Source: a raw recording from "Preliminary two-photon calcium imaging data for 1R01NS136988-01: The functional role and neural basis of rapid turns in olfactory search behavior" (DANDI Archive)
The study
The authors image GLNO neurons, which relay self-motion information through the paired noduli of the central complex to the EPG compass neurons that track heading. Tethered flying Drosophila receive mechanical or visual stimulation simulating rotation at different speeds, to ask how mechanosensation contributes to estimating self-rotation during rapid flight turns (saccades).

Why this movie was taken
It is one of many recordings, from the visual yaw motion sessions; nobody chose it for what it shows, so it may be uneventful. The fly is a 3-day-old female (sub-30), UAS-GCaMP7f;UAS-tdTomato x R76E11-Gal4. The two noduli lie one above the other; which is the fly's left is not stated. Left panel: GCaMP7f, brighter with calcium. Right panel: tdTomato, an activity-independent reference, same field. The file's channel labels appear swapped; the panels follow the corrected assignment. The clip runs 0 to 59.67 s, 157 frames about 0.38 s apart, each averaging 6 raw frames (1617-2558 of 3104), so faster changes are blurred. Background subtracted, light smoothing, fixed contrast set separately per panel; no motion or bleaching correction. Scale, stimulus times and wing movements are not given; the picture may be rotated or mirrored.

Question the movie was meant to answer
Does GLNO calcium in each nodulus change during a visual yaw motion session, and if so when, and how do the two noduli compare?

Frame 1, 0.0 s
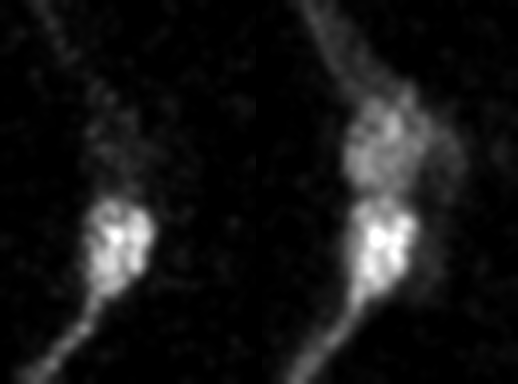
GLNO neurons carry self-rotation signals from the lateral accessory lobe and gall into the paired noduli. In the fly connectome they contact PEN neurons there, which shift the EPG heading signal around the compass as the fly turns. A difference in drive between the two noduli could therefore encode the direction and speed of a turn. This session asks whether visual yaw motion changes GLNO calcium, and whether it does so oppositely on the two sides.

Both GLNO arbors and their neurites are in view: tdTomato fills two abutting noduli, each joined by a tract leaving in the opposite direction. GCaMP7f is strongly lopsided. The lower nodulus and its neurite are bright, while the upper nodulus barely rises above background. The lower arbor also has more tdTomato, so part of the difference probably reflects expression or focal depth, but the upper arbor's tdTomato is clearly visible where its GCaMP7f nearly vanishes. GLNO calcium is thus probably higher on the lower side, although unequal sensor expression could contribute. The patchy signal within the lower nodulus, similar in both markers, likely follows dense clusters of terminals rather than local calcium hotspots. One frame cannot separate a response to rotation from a standing left-right difference; changes over time, judged against tdTomato, will test that.

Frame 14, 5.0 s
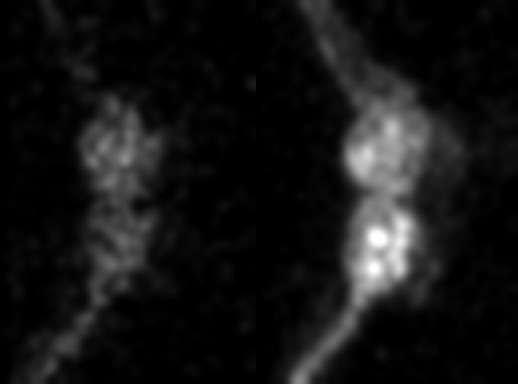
The GLNO population has just shifted its calcium from one side to the other. For about the first 4 s the lower nodulus stays strongly active, with fluctuations, while the upper stays near background. Between 4.2 and 5.0 s the lower arbor's GCaMP7f falls sharply, after perhaps starting to decline, and the upper arbor's rises, leaving the two close to equal. tdTomato stays bright in the lower nodulus, so its calcium really fell. The tdTomato channel brightens slightly in the upper one, probably because GCaMP7f light leaks into it rather than because focus changed.

The initial asymmetry was therefore largely activity, not a fixed difference in sensor expression. Opposite changes within about a second suggest that drive to one side was withdrawn as the other was recruited, as expected if turn direction or speed changed. That would alter the left-right balance reaching PEN neurons. Without stimulus or wing records, visual motion and the fly's own steering remain equally possible triggers.

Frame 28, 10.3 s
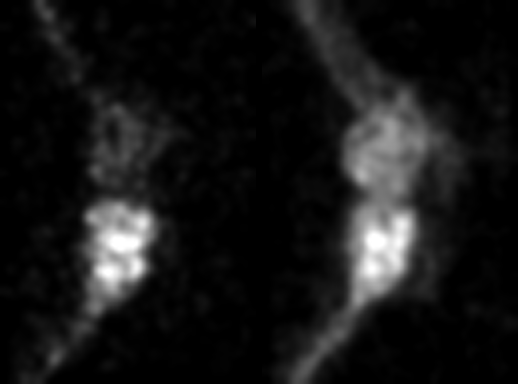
The GLNO population completes its switch to the upper side, then flips back. After the balance point at 5.0 s, the upper arbor's GCaMP7f keeps rising to a plateau around 7-8 s, while the lower arbor fades nearly to background. The upper arbor has dimmed slightly by 9.6 s. By 10.3 s the lower arbor is at full brightness and the upper is faint. The neurites change with their arbors, whereas tdTomato stays nearly steady, so focal shift cannot explain the reversal.

The nearly silent lower side shows that the imbalance can truly invert, strengthening the case for signed, direction-dependent drive. The return takes about 0.7 s, close to what sensor decay allows, so input probably switched abruptly. The earlier, slower handover suggests a more gradual change in drive. Opposed inputs or mutual inhibition could link the sides. The lower arbor's higher peak may reflect its greater expression. A reversing visual stimulus or alternating steering both fit.

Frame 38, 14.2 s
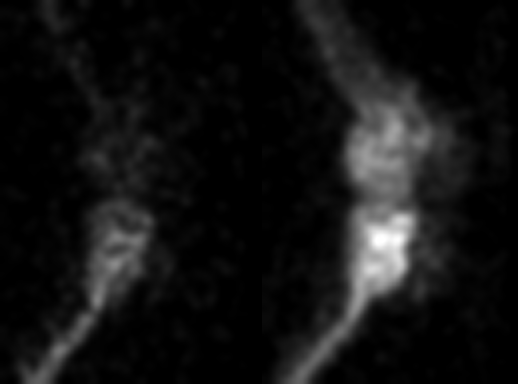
The GLNO neurons of the lower nodulus hold high activity for about 3 s, with brief dips, then lose most of it without the other side taking over. Lower-arbor GCaMP7f stays high through 13.4 s, falls steeply at 13.8 s and by 14.2 s is down to about 40% of that level, while its tdTomato remains bright, so calcium really dropped. The upper arbor, already faint at 10.3 s, fades a little further and stays near background.

The lower side still leads, at a reduced level, so this is a lapse in its drive rather than silence. Losing much of that drive does not immediately recruit the upper side. This mildly weakens simple release from mutual inhibition and favours partly separate inputs, although the remaining lower activity could still hold the upper side down, or a delayed rise could follow. Rotation may have slowed or stopped.

The lower neurite brightens during the plateau and stays bright as its arbor dims, so neurites do not always track their arbors as I suggested. Slower calcium clearance there is plausible; a small focal change may contribute.

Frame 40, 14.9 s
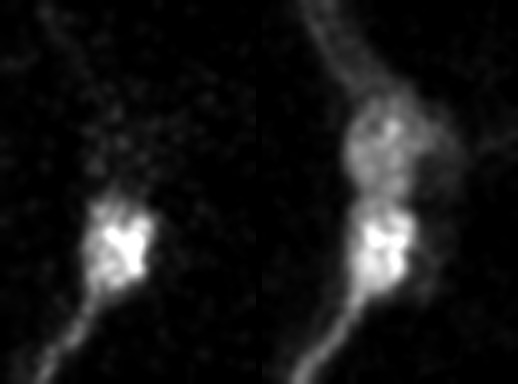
The GLNO neurons of the lower nodulus are driven again after only a brief lapse. Their arbor's GCaMP7f has clearly recovered by 14.5 s and is back near its earlier peak by 14.9 s, while tdTomato there barely changes, so calcium truly rose. The brightest GCaMP7f roughly overlies the tdTomato-rich terminals, suggesting broad recruitment of the arbor rather than a local hotspot.

The upper arbor stays near background throughout, so the delayed upper rise I left open did not come. The same side paused and resumed, which separates this dip from the earlier reversals and further supports partly independent inputs. A short interruption of motion in one direction, or a brief steering change that cancelled the lower side's drive, would both fit.

The lower neurite does not brighten with its arbor and looks slightly dimmer than at 14.2 s. Lagging, slower calcium there could explain this, as could a small focal change.

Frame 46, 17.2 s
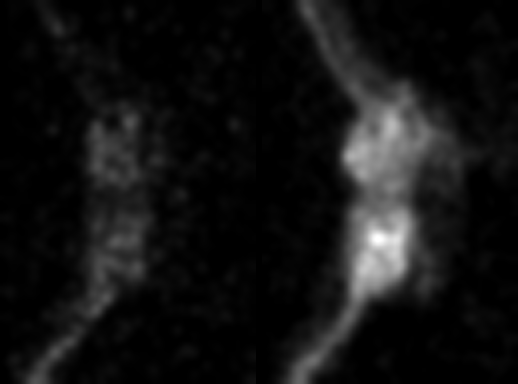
The GLNO neurons of the lower nodulus lose their drive again, and this time the upper side begins to take over. Lower-arbor GCaMP7f stays high until about 16.1 s, eases by 16.4 s, then drops steeply to a low level by 17.2 s. The upper arbor, near background until then, becomes faintly visible at 16.8 s and clearer at 17.2 s, so the two noduli are now almost equal, both weakly active.

tdTomato in the lower arbor dims only slightly, far too little to explain the calcium loss. It barely changes in the upper arbor, so that small rise is probably calcium too.

The decline spreads over roughly a second, much like the 5 s handover. Drive may have waned as rotation slowed or began to reverse, but an abrupt stop smoothed by calcium clearance and sensor decay could look similar. The lower neurite again outlasts its arbor, supporting slower clearance there. Whether the upper side is fully recruited will separate a reversal from another pause.

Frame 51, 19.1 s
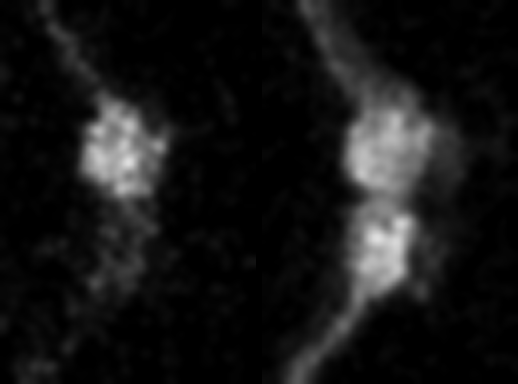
The GLNO population completes a second reversal, so the lower side's 17.2 s decline was the start of a handover, not another pause. The upper arbor is recruited in two steps: its GCaMP7f rises to a modest level by 17.6 s, stays roughly there through 18.4 s, then brightens strongly by 18.7 s and a little more by 19.1 s. Its neurite becomes clearer too, while its tdTomato hardly changes, so this is calcium rather than focus.

The lower arbor stays weakly active throughout. The upper side's main rise therefore comes over a second after the lower side collapsed, with little further loss there. That timing argues for a fresh excitatory drive to the upper side rather than simple release from inhibition. Rotation probably slowed or stayed weak near the reversal, then strengthened in the new direction, whether imposed visually or by the fly's own steering.

The lower neurite fades markedly by 17.6-18.0 s, after its arbor, which fits slower calcium clearance there.

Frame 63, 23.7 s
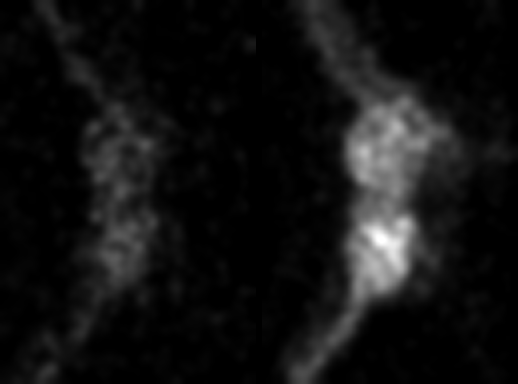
The GLNO neurons of the upper nodulus lose their drive in stages, leaving both sides weakly and almost equally active. Upper-arbor GCaMP7f is already lower by 19.9 s and at about half its peak by 20.7 s, recovers most of the way by 21.8 s, then declines steadily to a low level by 23.7 s. tdTomato there changes far less, so calcium really fell and returned.

The upper side can therefore weaken and resume, as the lower side did near 14 s, and its intermediate levels suggest graded drive rather than an on-off switch. Weakening rotation, briefly renewed, would fit, whether visual or from the fly's own steering.

The lower arbor stays weak throughout the upper dip, which argues against tight mutual inhibition, and brightens only slightly by 23.7 s while its tdTomato is nearly steady. This balance resembles the 17.2 s handover, but the lower side's recruitment is not yet established.

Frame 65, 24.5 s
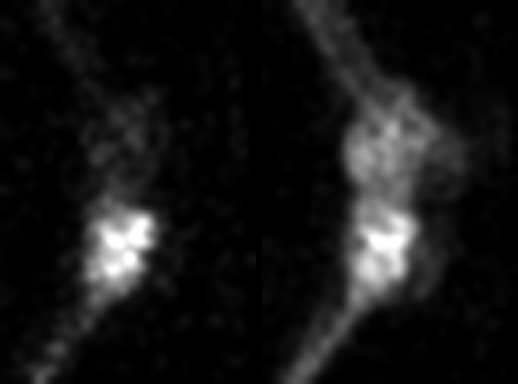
The GLNO neurons of the lower nodulus are now strongly recruited, so the weak balance at 23.7 s was a handover after all. Their arbor's GCaMP7f is clearly raised by 24.1 s and at full brightness by 24.5 s, while tdTomato there changes little, so calcium rose. The whole arbor brightens, most strongly near the tdTomato-rich terminals, again suggesting broad recruitment.

The upper arbor had already lost most of its activity and now dims only slightly further. As at 19.1 s, the newly active side rises after its partner has fallen, which favours fresh excitation over release from inhibition.

Both switches to the lower side took under a second, whereas both switches to the upper side were drawn out. Drive may start more abruptly in one direction, from the stimulus or the fly's steering, though two examples of each are few.

The lower neurite is still faint at 24.1 s and brightens only modestly by 24.5 s, consistent with calcium lagging there.

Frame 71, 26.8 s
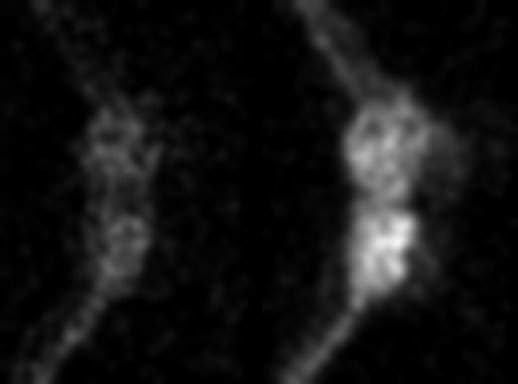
The GLNO neurons of the lower nodulus lose their drive again after a burst of only about 1.5 s, and both sides end weakly and almost equally active. Lower-arbor GCaMP7f stays high through 25.6 s, then steps down at 26.0 and 26.4 s to a low level by 26.8 s. The whole arbor dims, while tdTomato there stays bright and falls only slightly at the end, so calcium really dropped.

This fall, over about 1.2 s, is slower than the rise near 24 s. Drive may have waned, but a sudden stop smoothed by calcium clearance and GCaMP7f decay could also contribute.

The upper arbor's GCaMP7f rises only faintly, mostly by 26.8 s. The tdTomato channel brightens slightly there, partly as expected from GCaMP7f light leaking into it, so the rise is probably calcium. This resembles 17.2 s: a third handover to the upper side may be starting, but a pause remains possible. The lower neurite again outlasts its arbor.

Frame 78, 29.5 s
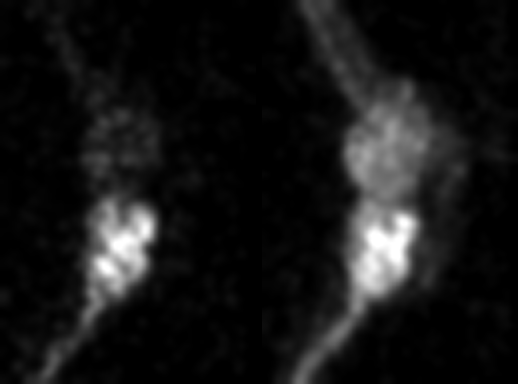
The GLNO population makes a weak, short-lived handover to the upper side, then switches abruptly back. At 27.2 s both arbors brighten together to a similar modest level, the lower partly rebounding as the upper rises. The upper then stays near that level through 28.7 s while the lower fades to weak activity by 28.3 s. The 26.8 s decline therefore led into a handover, but the upper side never reaches its earlier peaks, which again points to graded drive. The brief joint rise suggests a shared or partly independent drive rather than a pure exchange.

The lower arbor then brightens strongly between 28.7 and 29.1 s and peaks by 29.5 s, as the upper arbor sinks nearly to background. Changes in the tdTomato channel are small and follow the calcium, as leaking GCaMP7f light would. Unlike at 24 s, the upper side loses its remaining activity while the lower rises, so reciprocal inhibition or opposed inputs may contribute here.

This is the third sub-second switch to the lower side, strengthening the suspicion that its drive starts more abruptly, whether from the visual stimulus or the fly's steering. The lower neurite again brightens after its arbor.

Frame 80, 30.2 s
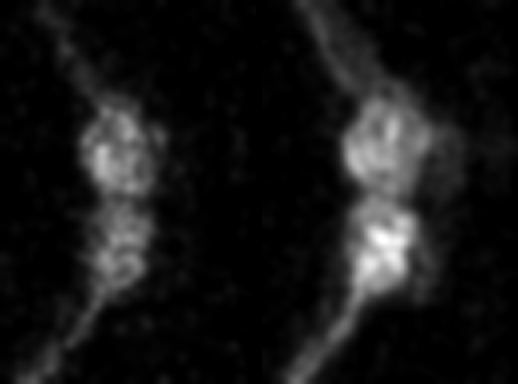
The GLNO population switches abruptly to the upper side after a lower-side burst of only about a second. The lower arbor's GCaMP7f has eased by 29.8 s while the upper is still near background. By 30.2 s the upper arbor is bright throughout, about matching the lower, which has dropped to a moderate level. The tdTomato channel dims somewhat in the lower nodulus and brightens slightly in the upper, by about what leaking GCaMP7f light would give, so the upper arbor's nearly threefold rise is calcium.

The upper side can therefore be recruited within about 0.4 s, which weakens my suggestion that only the lower side's drive starts abruptly. The upper rise also begins before the lower arbor's calcium has cleared, so the overlap may be residual calcium and slow sensor decay rather than continuing drive to both sides. Opposed inputs swapping quickly would fit, as in a rapid reversal of visual motion or of the fly's own steering. The lower neurite dims along with its arbor this time, so its lag is not consistent.

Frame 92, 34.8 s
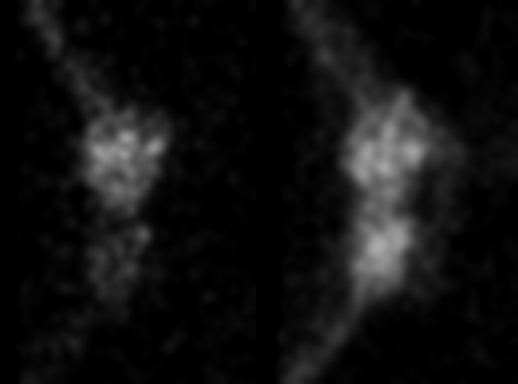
The GLNO population hovers near balance for about a second before the upper side takes a sustained lead, so the switch at 30.2 s was only a first surge. At 30.6 s the lower arbor has not fallen further and roughly matches or slightly exceeds the upper. By 31.0 s both have eased to similar, moderate-to-weak levels, while tdTomato stays nearly steady, so both sides lost calcium together, again arguing against a strict seesaw. By 31.4 s the upper arbor and its neurite are strongly active while the lower arbor is faint, and this imbalance persists through 34.4 s with modest fluctuations. A brief turn, a mixed or weak phase and then longer rotation in the same direction would fit, whether visually imposed or self-steered.

The lower neurite remains visible at 31.7 s and fades by 32.5 s, outlasting its arbor again.

Upper GCaMP7f is lower at 34.8 s, but tdTomato also dims and blurs in both noduli, so brain movement probably explains much of that drop. The upper side still dominates.

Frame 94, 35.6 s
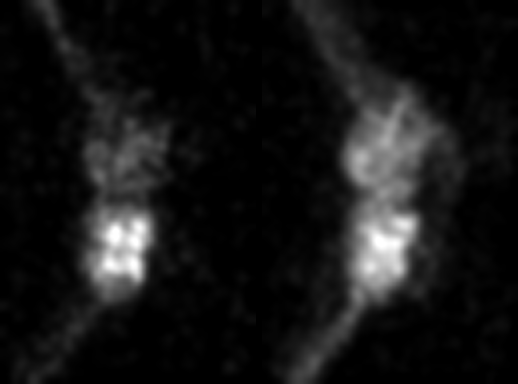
The GLNO population flips from the upper side to the lower within about 0.4 s, ending the long upper-dominant bout. At 35.2 s the upper arbor is still moderately active and the lower faint. By 35.6 s the lower arbor's GCaMP7f has jumped to full brightness throughout, while the upper has dropped to a low level. The tdTomato channel brightens in the lower nodulus, through leaking GCaMP7f light and continuing recovery from the movement, but far too little to produce the lower arbor's several-fold rise.

Opposed inputs exchanging quickly would fit, as would strong new drive to one side that inhibits the other. The upper arbor's residual signal may be calcium and sensor decay. This fourth sub-second switch to the lower side suggests a fast reversal of visual motion or of the fly's steering.

As tdTomato partly recovers at 35.2 s, upper GCaMP7f recovers in proportion but stays somewhat below its earlier level, so a modest genuine waning accompanied the 34.8 s drop. The upper neurite outlasts its arbor, while the lower remains faint, consistent with lagging neurite calcium.

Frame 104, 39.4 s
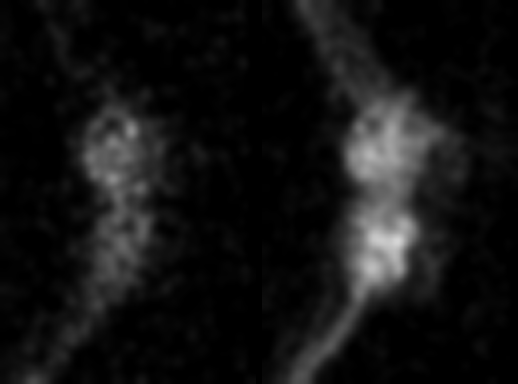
The GLNO neurons of the lower nodulus stay strongly driven for about 3 s, then lose that drive as the upper side begins to be recruited. Lower-arbor GCaMP7f remains high through 38.6 s; its small dip at 36.3 s coincides with dimmer, blurred tdTomato, so brain movement probably explains it. The upper arbor fades to near background by 36.7 s, supporting residual calcium and sensor decay after the 35.6 s flip.

Between 38.6 and 39.4 s the lower arbor collapses to weak activity and the upper rises to a modest level, slightly exceeding it. The tdTomato channel falls a little in the lower nodulus and brightens in the upper, but by about what leaking GCaMP7f light would give, so both changes are calcium. So steep a fall suggests that drive ended abruptly, as rotation stopped or reversed, visually or by the fly's own steering. Whether the upper side strengthens will separate these.

The lower neurite brightens by 36.7 s, after its arbor, and remains visible at 39.4 s, again consistent with slower calcium there.

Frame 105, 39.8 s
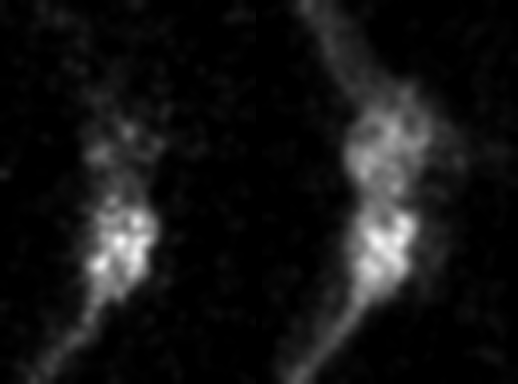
The GLNO population returns to the lower side within about 0.4 s, so the exchange at 39.4 s was only a brief interruption and not the start of a sustained upper-side bout. The lower arbor's GCaMP7f more than doubles, from weak to strong throughout, brightest near the tdTomato-rich terminals, while the upper arbor falls to a few faint patches. The tdTomato channel changes modestly on each side, in step with the calcium, as leaking GCaMP7f light would give, so a focal shift is unlikely to explain the swap.

As near 14 s, the lower side lapses and resumes, but here the upper side was modestly active during the gap. A short counter-turn would fit, as would a pause in rotation with weak activity on both sides, whether visually imposed or self-steered.

The lower neurite becomes modestly clearer along with its arbor, so no lag is resolvable in this rise.

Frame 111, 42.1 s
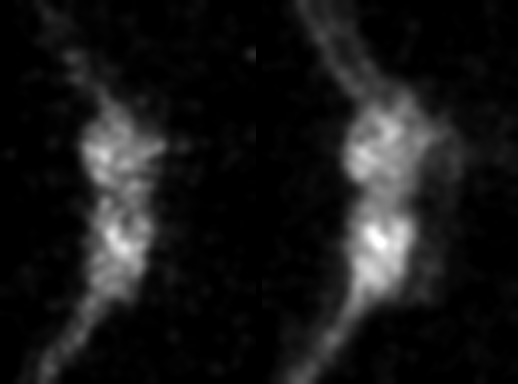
The GLNO neurons of the lower nodulus stay strongly driven for about 2 s, then the upper side is recruited within about 0.4 s, leaving both moderately active. Lower-arbor GCaMP7f is highest near 40.2-40.5 s. Its dip at 40.9-41.3 s accompanies dimmer, blurred tdTomato and largely reverses as tdTomato recovers by 41.7 s, so brain movement probably explains much of it.

The upper arbor sinks to near background by 40.5 s and regains only a faint signal by 41.7 s. At 42.1 s it brightens throughout, while the lower drops to a roughly similar level. The tdTomato channel brightens modestly in the upper nodulus, by about what leaking GCaMP7f light would give, and stays bright in the lower, so the exchange is calcium.

As at 30.2 s, the upper side rises before lower calcium clears. This second such overlap fits rapidly swapped drive, blurred by sensor decay, during a visual or self-steered reversal; brief co-activation remains possible. The upper neurite appears with its arbor, while the lower neurite stays bright as its arbor falls.

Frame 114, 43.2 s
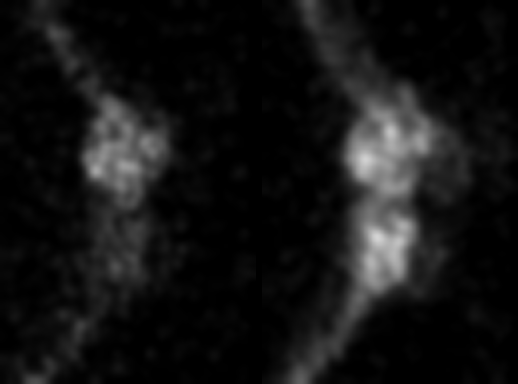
The GLNO population completes its handover to the upper side, with the lower side giving way over about a second. The lower arbor's GCaMP7f falls by about a quarter between 42.1 and 42.5 s, by a further 40% to 42.8 s, and is faint by 43.2 s. The upper arbor stays active throughout, perhaps strongest at 42.8 s and a little dimmer at the end. tdTomato dims only modestly in the lower nodulus and changes little in the upper, so the lower calcium loss is real.

In other work on fly neurons GCaMP7f halves in about 0.28 s (PMC10060165), so after an abrupt stop the sensor alone should lose about 60% of its signal each frame. The first step here is slower than that. The lower side may therefore have kept some drive until about 42.5 s, making brief co-activation plausible, as if rotation passed through a weak or mixed phase before reversing, visually or self-steered. Slow calcium clearance is an alternative.

The lower neurite already dims at 42.5 s, together with its arbor, so slower neurite clearance is not a general rule.

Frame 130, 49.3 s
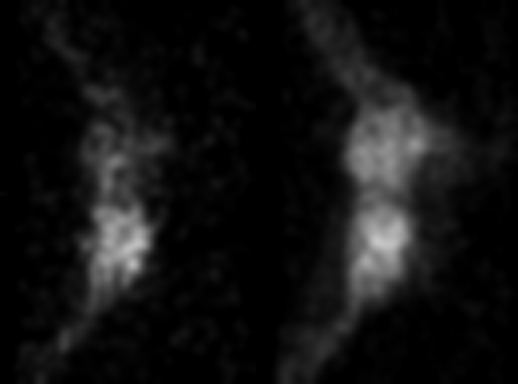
The GLNO populations of both noduli become strongly active together for about 2 s, before the balance swings back to the lower side. The lower arbor is still faint at 44.0 s, then its GCaMP7f jumps by 44.4 s while the upper stays bright, and both remain high, the lower with fluctuations, through 46.3 s. tdTomato is no brighter in either nodulus, so focus does not create this co-activity, although some frames are blurred by brain movement.

Earlier balanced moments were mostly weaker or brief. High calcium on both sides for nearly 2 s is good evidence against strict mutual exclusion, and it suggests a shared drive, such as flight state or arousal, added to the direction signal. Rapidly alternating turns, merged by sensor decay and frame averaging, fit less easily, because the upper arbor hardly loses its level, but remain possible. Either way, the left-right difference reaching PEN neurons would be small on average.

From 46.7 to 47.8 s the lower side lapses and the upper dominates; dimmer tdTomato in the lower nodulus exaggerates this in some frames but not at 47.0 s. The sides are near-equal at 48.2 s, and by 49.3 s the upper arbor is low and the lower strong. Upper tdTomato also dims and blurs, so brain movement contributes, but the GCaMP7f loss is larger.

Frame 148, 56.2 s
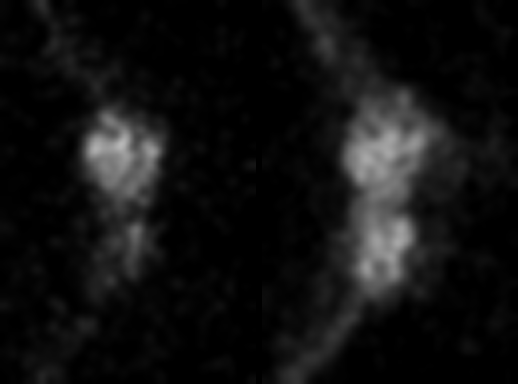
The GLNO population moves through a graded, uneven exchange: the lower side's lead lapses, returns in two steps, then gives way to the upper side. At 50.1-50.9 s the lower arbor's GCaMP7f has dropped as the upper rises, leaving both moderately active with the upper slightly ahead by the end. The lower side is strong again at 51.3 s while the upper is still high, loses its lead briefly at 52.0 s, and is strong at 52.8-53.9 s as the upper sinks to near background. It falls by 54.7 s, the sides are near-equal at 55.1-55.5 s, and by 56.2 s the upper is strong and the lower faint. Brain movement dims tdTomato in several of these frames, notably 54.7-55.1 s, but both arbors stay clearly visible and the GCaMP7f reversal is much larger.

The sides change mostly reciprocally here, unlike the joint activity near 45 s. Balance at moderate rather than weak levels, as at 17 s, fits push-pull direction signals on a shared drive that probably varies. Alternation faster than the 0.4 s frames remains possible, from visual motion or steering.

The lower neurite dims along with its arbor by 54.7 s and has nearly vanished by 56.2 s, so it shows no clear lag in this fall.

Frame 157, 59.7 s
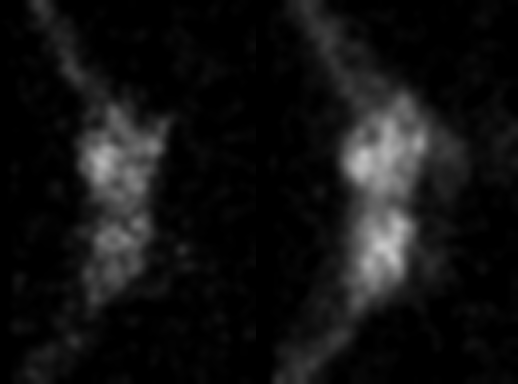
The GLNO neurons of the upper nodulus lead for most of the last 3.5 s, but lapse once to near balance and ease again at the end. The upper arbor's GCaMP7f is strong through 57.4 s apart from a dip at 57.0 s when brain movement dims tdTomato. It then falls by about 40% at 57.8 s, leaving it level with the modestly active lower arbor. tdTomato is bright in both noduli at that moment, so this drop is calcium. The upper arbor recovers by 58.5 s while the lower fades, then eases at 59.7 s as the lower rises to a moderate level. tdTomato brightens in both noduli at the end, so recovering focus may inflate the lower rise, but the upper easing is real.

The lower side barely changes as the upper lapses at 57.8 s, so drive to one side can weaken without the other being recruited. That fits graded, partly separate inputs that vary with turn strength. The final opposite change could begin another handover, but the clip ends first.

Over the minute, GLNO calcium in both noduli fluctuated strongly, mostly in opposition but sometimes together. Without stimulus or wing records, visual yaw motion cannot be separated from self-steering as the cause.

